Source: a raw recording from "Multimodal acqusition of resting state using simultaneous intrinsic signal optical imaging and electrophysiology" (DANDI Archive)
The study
The sensorimotor cortex of two anaesthetised squirrel monkeys was recorded at rest over 35 sessions, with intrinsic signal optical imaging and a 32-channel linear electrode array used together, so that spontaneous blood-related fluctuations can be compared with local neural activity.

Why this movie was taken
It is one session of that collection, not chosen for its content, and may be uneventful. Adult male monkey W (6 years), array in motor/premotor cortex, no stimulus, no dye. Left: a still reference photo of surface vessels, contrast-stretched and repeated in every frame. Right: change in reflected 630 nm light (dR/R), fixed contrast from -0.039% (black) to +0.039% (white). Mid-gray is no change; darker usually means more deoxygenated haemoglobin, brighter less: a slow, indirect sign of neural activity, without single-cell resolution. Harsh black-and-white speckle is likely glare, electrode or noise. The data were already processed by the authors, apparently filtered to slow fluctuations; 0.7 px smoothing was added, with no motion correction at this step. Raw frames 1101-1420 of 1810 (2 per s), averaged in pairs: 160 frames, 1 s apart, clip time 0-159 s. Scale not recorded; the view may be rotated or mirrored. The electrical recording is not shown.

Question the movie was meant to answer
Does the reflectance of the resting cortical surface change over time, and if so where and how?

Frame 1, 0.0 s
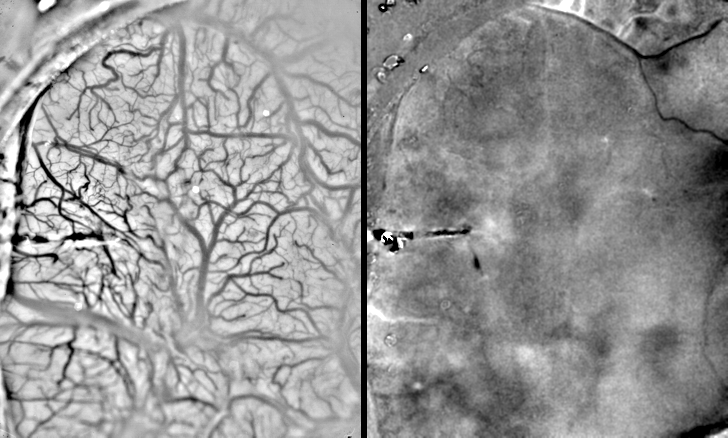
The exposed sensorimotor cortex of an anaesthetised monkey sits at rest, its neurons and glia fed by pial arteries that branch, dive into the grey matter and drain through capillaries into the veins whose trees cover the reference photograph. At 630 nm deoxyhaemoglobin absorbs far more than oxyhaemoglobin, so reflectance mainly follows the balance between oxygen use and fresh blood supply. In other work, local firing raises oxygen use, and arterioles then dilate and usually deliver more oxygen than is consumed; arterioles also oscillate spontaneously near 0.1 Hz, and breathing, blood pressure and anaesthetic depth shift the whole bed. With no stimulus, the recording asks whether such fluctuations arise, and whether they are local or shared.

At this moment the cortex is close to its baseline but not uniform. Soft-edged patches, broader than single small vessels, lie slightly above or below it: tissue just beyond the electrode shaft appears relatively oxygenated, while patches in the cortex farther from the array look more deoxygenated. Such patches probably reflect capillary-bed oxygenation, though one frame cannot separate this from blood volume changes. A sharply dark vessel near the window's margin could carry deoxygenated blood or simply have moved. The harsh contrast along the shaft is glare, not physiology.

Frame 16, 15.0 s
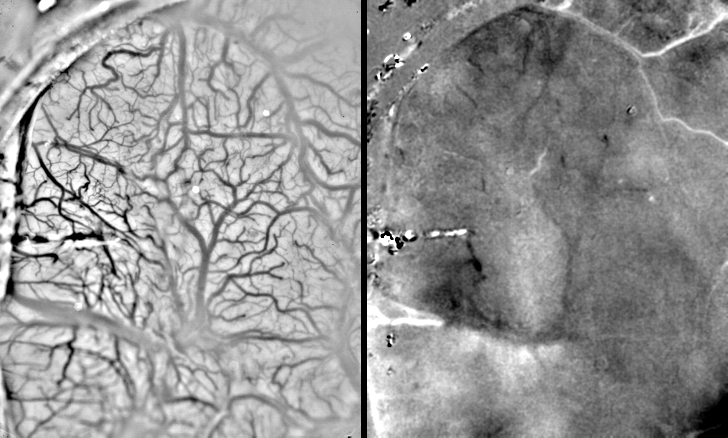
The resting cortex does not stay at one balance: within 15 s its perfusion pattern reorganises territory by territory, with no stimulus. A dark focus builds from about 5 s where the central vascular tree meets the large crossing vessel, is strongest at 7-10 s, and has thinned to a strip along that vessel by now. If this junction is venous, more deoxygenated blood probably drained or pooled there.

Meanwhile the central trunk brightens at 8-11 s, then darkens relative to the tissue on its array side, which now forms a relatively oxygenated patch bounded by the trunk and crossing vessel. Cortex between the shaft and that vessel is darker instead. Such borders suggest separate supply or drainage territories and slow arteriolar vasomotion, though a local neural cause cannot be excluded.

The peripheral vessel switches from dark to bright, its distal part later. Staged blood changes could explain this, but movement or calibre change remains possible. The earlier bright patch at the electrode tip has faded, so it was transient.

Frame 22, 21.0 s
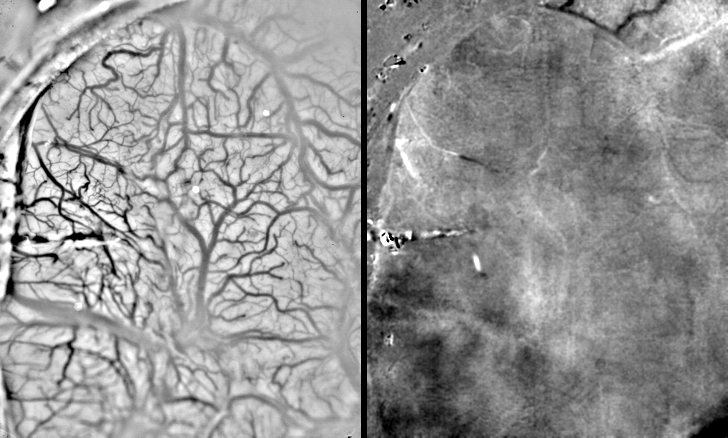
The cortex loses its sharp territorial pattern, and the tissue beyond the large crossing vessel swings from relatively oxygenated to relatively deoxygenated. The patch beside the central trunk first brightens and narrows toward the vascular junction, peaking around 18-19 s, then loses its border by 20-21 s. Beyond the crossing vessel, the tissue fades toward baseline by 18-19 s and turns patchily dark, most steeply in the last two seconds. The dark strip along that vessel also breaks up, leaving it slightly lighter than its flanks, as if less deoxygenated blood now fills it.

A reversal within seconds fits slow vasomotion, with supply falling behind oxygen use, but one swing does not establish a rhythm. Darkness now lies on both sides of the vessel, weakening my earlier reading of it as a territorial border. Cortex at the far end of the window returns toward baseline meanwhile. That shows local differences, but it cannot exclude a shift shared by the whole bed: the average over the field stays almost constant, so any common rise or fall was probably removed in processing, and some local reversals may be only relative.

Short vessel segments near the electrode tip and window margin turn bright from 17-18 s; calibre change or slight movement could explain these.

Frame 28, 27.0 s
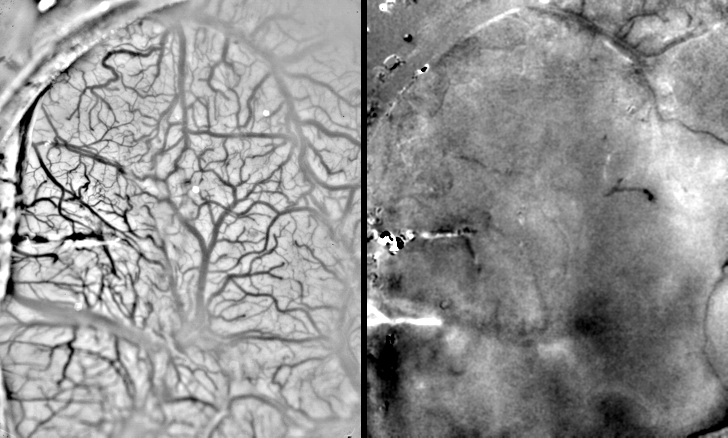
The resting cortex shifts its oxygenation contrast from the array side to the far side of the window, slowly until 24 s and faster from 25 s. Tissue between the shaft and the large crossing vessel returns toward baseline, and much of the tissue beyond that vessel lightens, although its margin stays dark. Its swing from bright to dark and back takes more than 12 s. That is slower than the 0.1 Hz on which vasomotion is usually centred (PMC12285523), and the record keeps almost nothing faster than 0.1 Hz, so tempo alone cannot identify the cause.

Far from the array, tissue around the large curving vessel brightens strongly, while a dark patch grows beside the base of the central trunk, on its far side. Supply probably outpaces oxygen use in one area and lags in the other; shifting blood volume or local neural activity could also contribute.

The segment at the electrode tip turns from bright to dark, while the shaft shows paired bright and dark edges, so slight movement of the shaft is possible. A slender forked vessel that runs beside the crossing vessel and ends abruptly near it turns bright from 25 s. Its whole width changes with one sign, so altered calibre or blood content is likelier there than a sideways shift.

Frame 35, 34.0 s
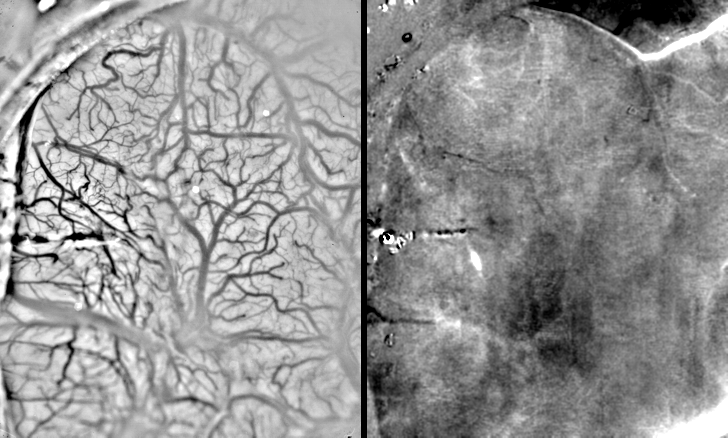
The cortex first holds its uneven oxygen balance, then lets most of it go. Until about 30 s, the dark focus on the far side of the central trunk's base deepens; between 30 and 32 s it weakens, the relatively oxygenated tissue around the curving vessel returns toward baseline, and the dark patches beyond the crossing vessel fade. Supply and oxygen use probably come back toward balance in several places together. Slow filtering could also make these returns look linked.

From 32 s, a new dark patch grows on the array side of the trunk, where tissue was relatively oxygenated at 15 s, with fine, lighter vessels threading through it. Relative deoxygenation there is plausible, but straight-edged streaks suggest that sensor noise contributes. Tissue at the window's opposite end from the crossing vessel lightens.

The electrode-tip segment flips bright as the slender vessel beside the crossing vessel turns dark. Each changes with one sign across its width, while a rigid sideways shift should leave paired edges on vessels throughout the field. Opposite changes of calibre or blood content in two vessels are therefore likelier than movement. Opposite margins also swing in opposite directions, which near-constant average brightness would favour on its own.

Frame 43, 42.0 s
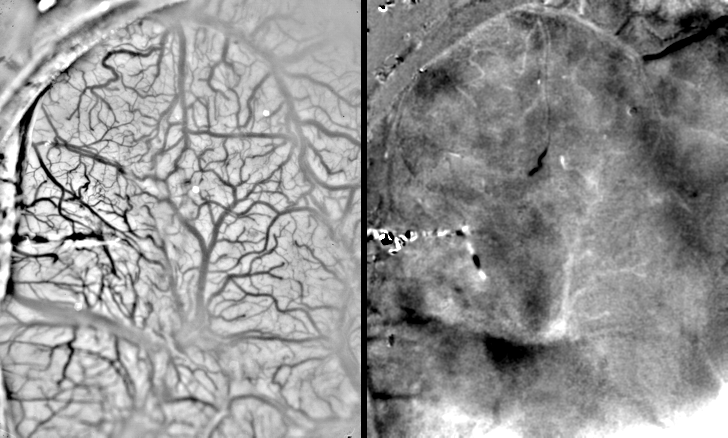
The cortex again sorts its oxygen balance by vascular territory, and the vessels themselves now take part. The new dark patch on the array side of the central trunk deepens into a column by 37-38 s, then partly fades. Its border along the trunk makes real relative deoxygenation likelier, so I gave sensor noise too much weight at 34 s. A second dark area forms just beyond the vascular junction and by 41-42 s contracts to a sharp wedge.

The trunk brightens from about 37 s, first with the adjoining crossing vessel, then into its far-side branches by 41-42 s. If these are veins, they probably carry less deoxygenated blood or have narrowed; the continuous tree is hard to explain by displacement alone. Cortex near the far side margin darkens late, so the change is not uniform.

Between 39 and 41 s the peripheral vessel's margin segment turns dark across its whole width, while its finer branches are still faintly light at 42 s. A rigid shift would not leave the branches behind, so dilation or added deoxygenated blood starting near the margin is likelier. Part of the electrode-tip segment flips too. A short vessel segment beyond the trunk's upper branches also darkens from 38 s, perhaps through local calibre change.

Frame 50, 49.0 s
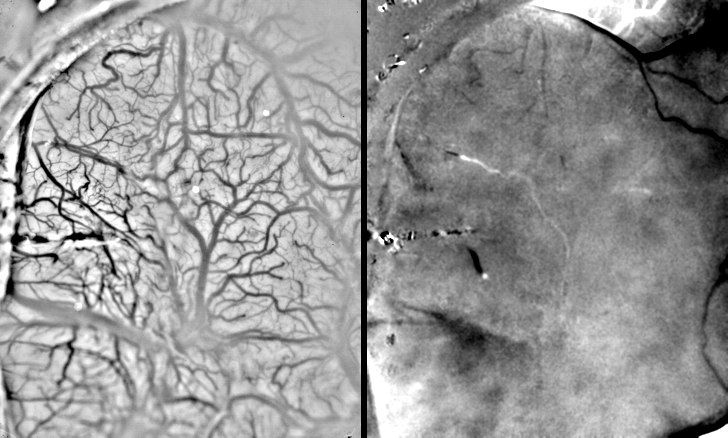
The cortex gives up most of its territorial oxygen differences, while changes become concentrated in vessels. The pattern barely moves until 44 s; by 46 s the deoxygenated column beside the central trunk and the wedge beyond the junction are weakening, and by 49 s only a diffuse remnant of the wedge persists. Tissue farther along the crossing vessel, near the array-side margin, brightens. Supply probably catches up with oxygen use in several territories at similar times, perhaps through vasomotion.

The trunk's broad brightness fades, leaving a thin bright line that follows an oblique vessel into the trunk's array-side branch. Less deoxygenated blood or narrowing could produce this. On the far side, the peripheral vessel's darkness passes from its margin, dark since about 40 s, into its branches at 43-44 s and is strong throughout by 46 s. Spread along one branching vessel, outer trunk first, suggests dilation travelling down an artery, or a change in the blood filling it. The short dark segment near the trunk's upper branches fades by 48 s, so its change was reversible.

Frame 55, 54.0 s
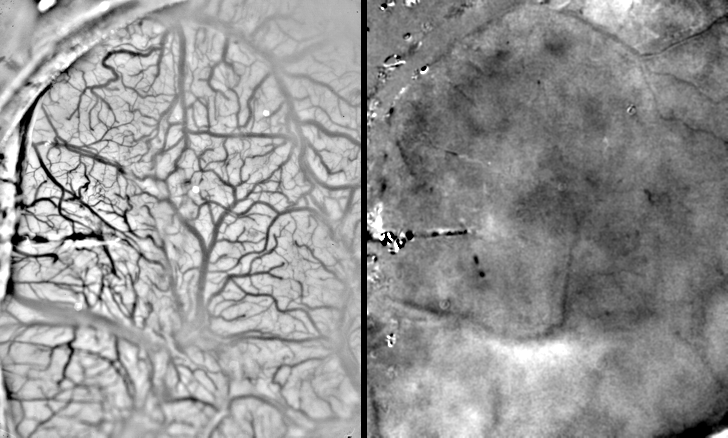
The cortex redraws its oxygen balance around the crossing vessel: tissue just beyond the vascular junction becomes relatively oxygenated, while much of the cortex served by the central tree becomes relatively deoxygenated. The old wedge's remnant fades from 51 s as a bright band appears beyond the junction and strengthens until now. Darkening spreads through the trunk's upper branches and far-side tissue, clearest from 53 s, while a patch at the electrode tip lightens slightly.

The trunk reverses too. Its bright line fades by 52 s and a dark line replaces it, continuing along the junction's rim. If the tree is venous, its tissue is probably now draining more deoxygenated blood into it; the similar timing supports this but shows no clear lag. Dilation is possible, and slight displacement could sharpen the paired dark and bright edges at the junction.

The far-margin vessel and its branches return almost to baseline, fastest after 52 s, as adjacent bright tissue dims. That change was reversible, but its cause remains unresolved.

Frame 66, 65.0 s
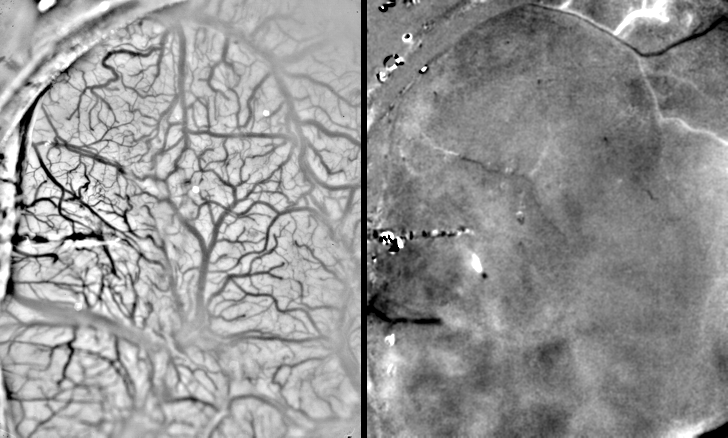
The central tree completes a reversible deoxygenation swing, while a separate change travels along the peripheral vessel. The trunk darkens until about 58 s, with its far-side branches joining in, then fades with its tissue to near baseline by 65 s. That continuous, branching signal favours altered blood content or calibre over the displacement I allowed for at 54 s.

The relatively oxygenated tissue beyond the junction contracts toward the junction from 58 s, fades mainly after 61 s, and gives way to dark patches. It was dark at 42 s, so the deficit returns to roughly the same place, perhaps through slow vasomotion. Calling this overshoot would go too far, because slow filtering holds each place near a zero average and so makes signals reverse.

The peripheral vessel brightens almost together, at its margin by 55 s and in its branches by 57 s. Its darkening is the ordered step: the margin segment turns dark at 62 s while the branches stay bright to the end of this interval. If it is an artery, this suggests dilation that starts upstream, and one rigid shift cannot explain it.

Near the array-side margin, the slender vessel beside the crossing vessel darkens from 60 s and nearby cortex follows; its cause is uncertain.

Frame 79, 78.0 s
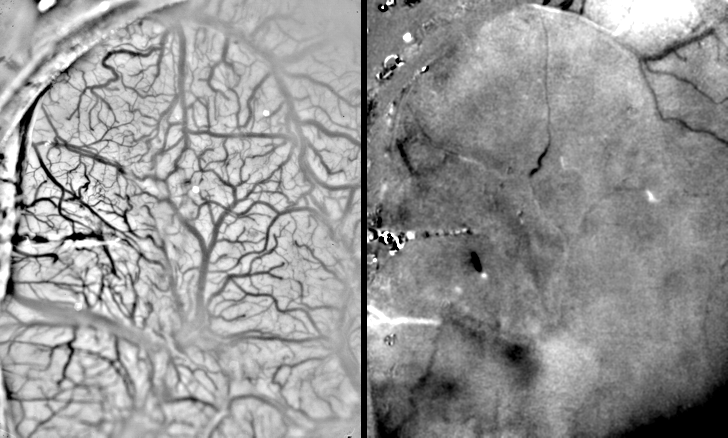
The resting cortex reverses many of its vessel signals within about 10 s, probably through widespread vasomotion. The long straight vessel at the end opposite the crossing vessel is light by 67 s at its inner segment, fades, then darkens there from 74 s and along most of its length by 76-78 s. A looping vessel near the array-side margin follows the same sequence. If these are arteries, they probably constrict and then dilate. The peripheral vessel's branches turn dark at 68-69 s, 6-7 s after its margin. The margin then only partly lightens, with paired dark and bright edges, and from about 75 s margin and branches darken together, so order along this vessel is not constant.

The slender vessel beside the crossing vessel instead goes from dark to bright at 74-76 s, so vessels do not share one phase. Opposite extremes grow at far window margins, which near-constant average brightness would favour even without movement.

Tissue beyond the crossing vessel deoxygenates until 67-69 s and partly recovers by 72-74 s. A new dark focus then sharpens beside the junction against a relatively oxygenated patch, so local supply mismatches re-form rather than settle.

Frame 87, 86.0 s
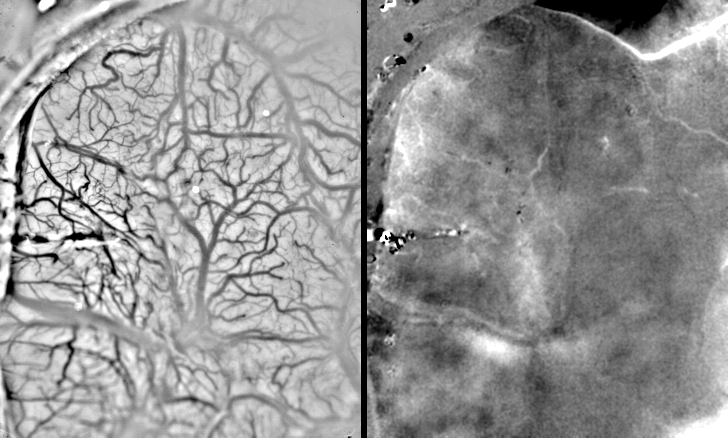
The cortex swaps which territory is relatively oxygenated, slowly at first and mostly between 83 and 85 s. Tissue on the far side of the central trunk's base brightens until 82-83 s, then falls back. Meanwhile the dark focus beside the junction persists to 83 s and gives way to a bright patch along the crossing vessel, and the column on the trunk's array side, deoxygenated at 37-42 s, brightens. Supply probably now exceeds oxygen use there while lagging elsewhere, as slow vasomotion would produce; local neural activity remains possible.

The long straight vessel fades by 82 s and its inner segment turns light by 86 s. The peripheral vessel brightens at its margin by 82 s while its branches are still dark; they fade later and turn light near 85 s. This repeated order supports the travelling change, probably of calibre. The segment near the trunk's upper branches brightens along its length, then dims.

Opposite window margins swap extremes together. A slight tilt could do this, but with average brightness held nearly constant, a gain at one margin tends to be matched by a loss elsewhere.

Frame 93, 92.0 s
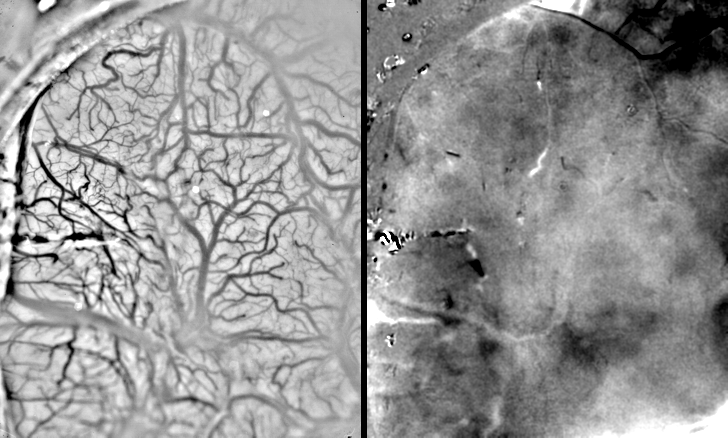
The cortex reverses the pattern it held at 86 s, in stages. The relatively oxygenated patch beyond the crossing vessel lasts to 89 s, then collapses by 91-92 s, and the column on the trunk's array side fades with it. Across the junction, tissue by the far side of the trunk's base deoxygenates, most strongly at 89-91 s, then softens. Central tissue meanwhile lightens broadly from 89 s. Supply probably falls behind oxygen use in some territories as it catches up in others.

The peripheral vessel repeats its ordered change: brightness reaches a fine distal branch by 88-89 s, just as the margin segment turns dark, and darkness enters the nearer branches by 91-92 s. The margin was also dark near 64-68 s and again at 76-79 s, so its dark phases return at intervals of about 12-15 s rather than on one slow cycle. This suggests irregular vasomotion, probably dilation travelling outward if the vessel is arterial.

The long straight vessel's inner segment brightens further, while a short segment near the electrode tip darkens from 88 s. Paired edges along the crossing vessel still allow slight movement there.

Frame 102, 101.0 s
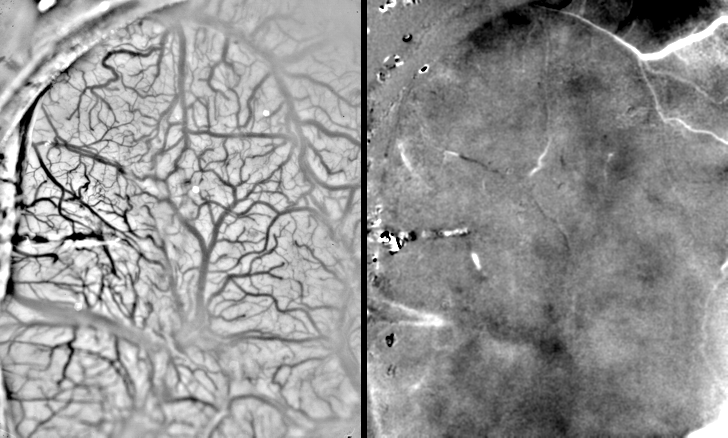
The central tree completes a second reversible swing, this time toward oxygenation, with vessel and tissue changing together. Central cortex was already lightening from 89 s; the trunk, its far-side branches and the tissue between them brighten sharply by 94 s and peak together at 95-96 s. At 98 s the finer far-side branches stand out more crisply against dimming tissue, but they are fading too, and almost all has gone by 100-101 s. Oxygen-rich blood filling that territory and the veins draining it within the same second or two would look like this; no transit delay can be resolved. Foci beyond the junction deepen to 95-96 s, then soften, so supply was not raised everywhere.

An oblique vessel meeting the trunk darkens from 96 s while the trunk is bright, so it probably belongs to a different vessel class or phase.

The peripheral vessel is dark into its branches until 96 s, then brightens from the margin at 98 s and throughout by 101 s. This repeats the ordered spread, about 16 s after the last bright phase. Simultaneous flips at the electrode tip and far margins leave movement possible.

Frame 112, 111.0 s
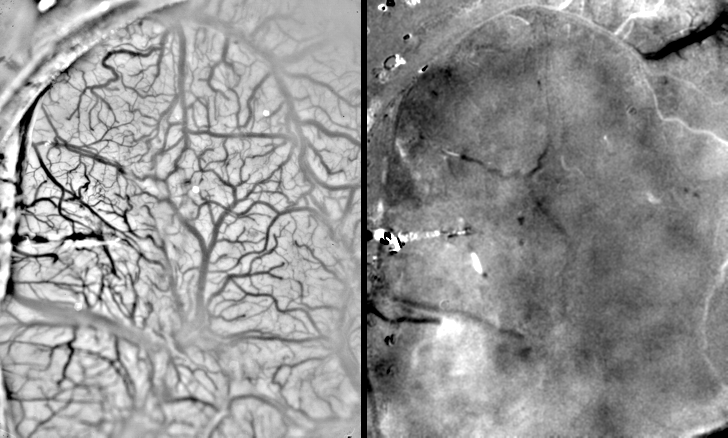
The central tree reverses its recent oxygenation, trunk first and then its array-side branch. By 103-105 s a broad deoxygenated area surrounds the trunk and the trunk darkens with it, both deepest at 104-105 s. The array-side branch keeps darkening to about 111 s, when the trunk line has nearly gone. Deoxygenated blood in the tree fits this, but trunk and neighbouring tissue change together, so this swing does not show tissue leading its vein. The oblique vessel darkens alongside that branch, weakening my 101 s claim that it belongs to another class or phase; a dark signal spreading through oblique vessel and branch could also be dilation of an artery running beside them.

The slender vessel beside the crossing vessel darkens from the array-side margin at 106 s, and the crossing vessel itself toward the junction by 108-109 s. Tissue beyond it becomes strongly oxygenated as the dark focus at the junction fades, so dilation that raises local supply is possible if the slender vessel is arterial.

The peripheral vessel's margin darkens from 107-108 s while its branches stay bright, about 18 s after its last such onset. The electrode-tip segment keeps its sign, arguing against one rigid shift.

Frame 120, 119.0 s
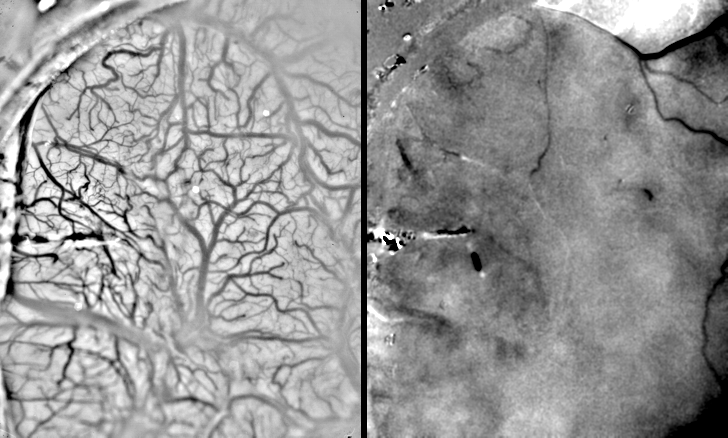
The cortex splits its oxygen balance along the central trunk: the far side becomes relatively oxygenated while the array side falls behind. The array-side column deoxygenates by 114-116 s beside a strengthening pair of dark foci beyond the junction, and a lighter trunk region marks its border. From 116 s far-side tissue lightens broadly, and by 118-119 s the column spreads into a softer dark territory reaching from the electrode tip toward the junction, while the paired foci fade. Supply probably recovers in one vascular territory and lags in the other, though shifting blood volume could contribute.

The peripheral vessel's branches fade by 114 s and are strongly dark by 118 s, some 7-10 s after its margin. That supports ordered spread, but slower than near 88-92 s, so its speed is not fixed. The long straight vessel darkens too, its inner segment strongest at 114-116 s; dilation is possible if these are arteries.

Between 116 and 118 s the electrode-tip segment reverses as the slender vessel beside the crossing vessel weakens. Each still changes with one sign across its width, so the shared timing is only weak evidence for movement.

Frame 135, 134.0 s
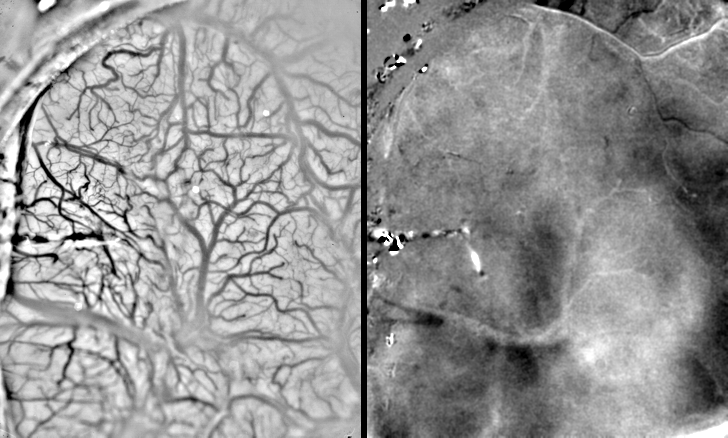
The cortex returns to a layout it held near 42-46 s: the array-side column and a focus beyond the junction deoxygenate, while the trunk and its far-side tissue become relatively oxygenated. It first loses its previous split, as far-side tissue fades toward baseline by 126 s. The column then starts near the junction at 129 s, fills along the trunk by 132 s and keeps its sharp border. This recurrence suggests that vascular architecture sets where supply mismatches form, though neural patterns could share those borders.

Far-side tissue and branches are both bright by 132 s, with a finer arching branch following at 134 s. A trunk bright beside a dark column probably drains mainly far-side tissue, if venous; no clear tissue-to-vessel lag appears here.

That arching branch was dark until 129 s, so its blood content or calibre reversed. The peripheral vessel's margin brightens by 124-126 s and its branches by about 128 s. A second, weaker dark phase then crosses it: a dark core appears within the bright margin at 131-134 s as the branches darken again. Here margin and branches change nearly together, so a fixed delay along the vessel does not hold. The electrode-tip segment and junction rim also flip after 126 s, so slight movement may sharpen the edges.

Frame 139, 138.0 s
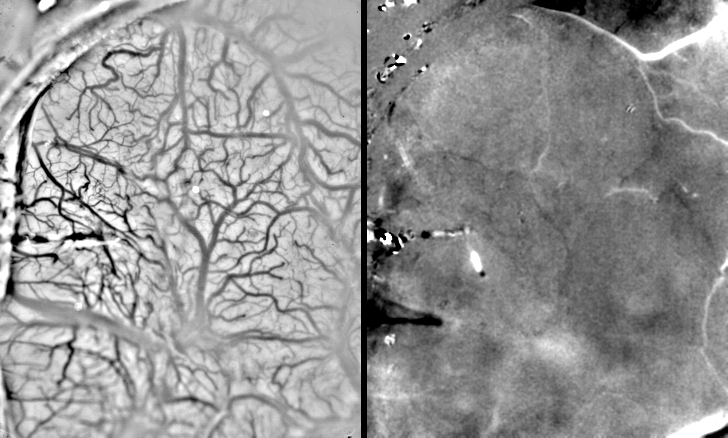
The cortex lets its split oxygen balance collapse within about 3 s, while several slender vessels change more sharply than the tissue. The array-side column recovers and the oxygenated far-side tissue fades together, mostly between 135 and 137 s; by 138 s the far side is slightly deoxygenated. The focus beyond the junction weakens as a compact oxygenated patch forms beside it. Supply and oxygen use probably rebalance here through vasomotion.

The trunk fades with its tissue, but the arching branch stays bright and now stands alone. A vein still draining oxygen-rich blood should keep the trunk bright too, so local narrowing, perhaps of an artery, seems likelier than shared drainage.

The peripheral vessel's margin regains full brightness at 135-137 s, and its branches reverse from dark to bright at 136-137 s, a second or so later at most. They recover from the brief dark phase of 131-135 s, not from the margin's earlier reversal near 124 s. The far-margin vessel brightens from 136 s. If these are arteries, constriction could be reducing supply. The slender vessel beside the crossing vessel darkens strongly as the electrode-tip segment brightens; opposite single-signed changes suit different calibre or blood content better than one shift.

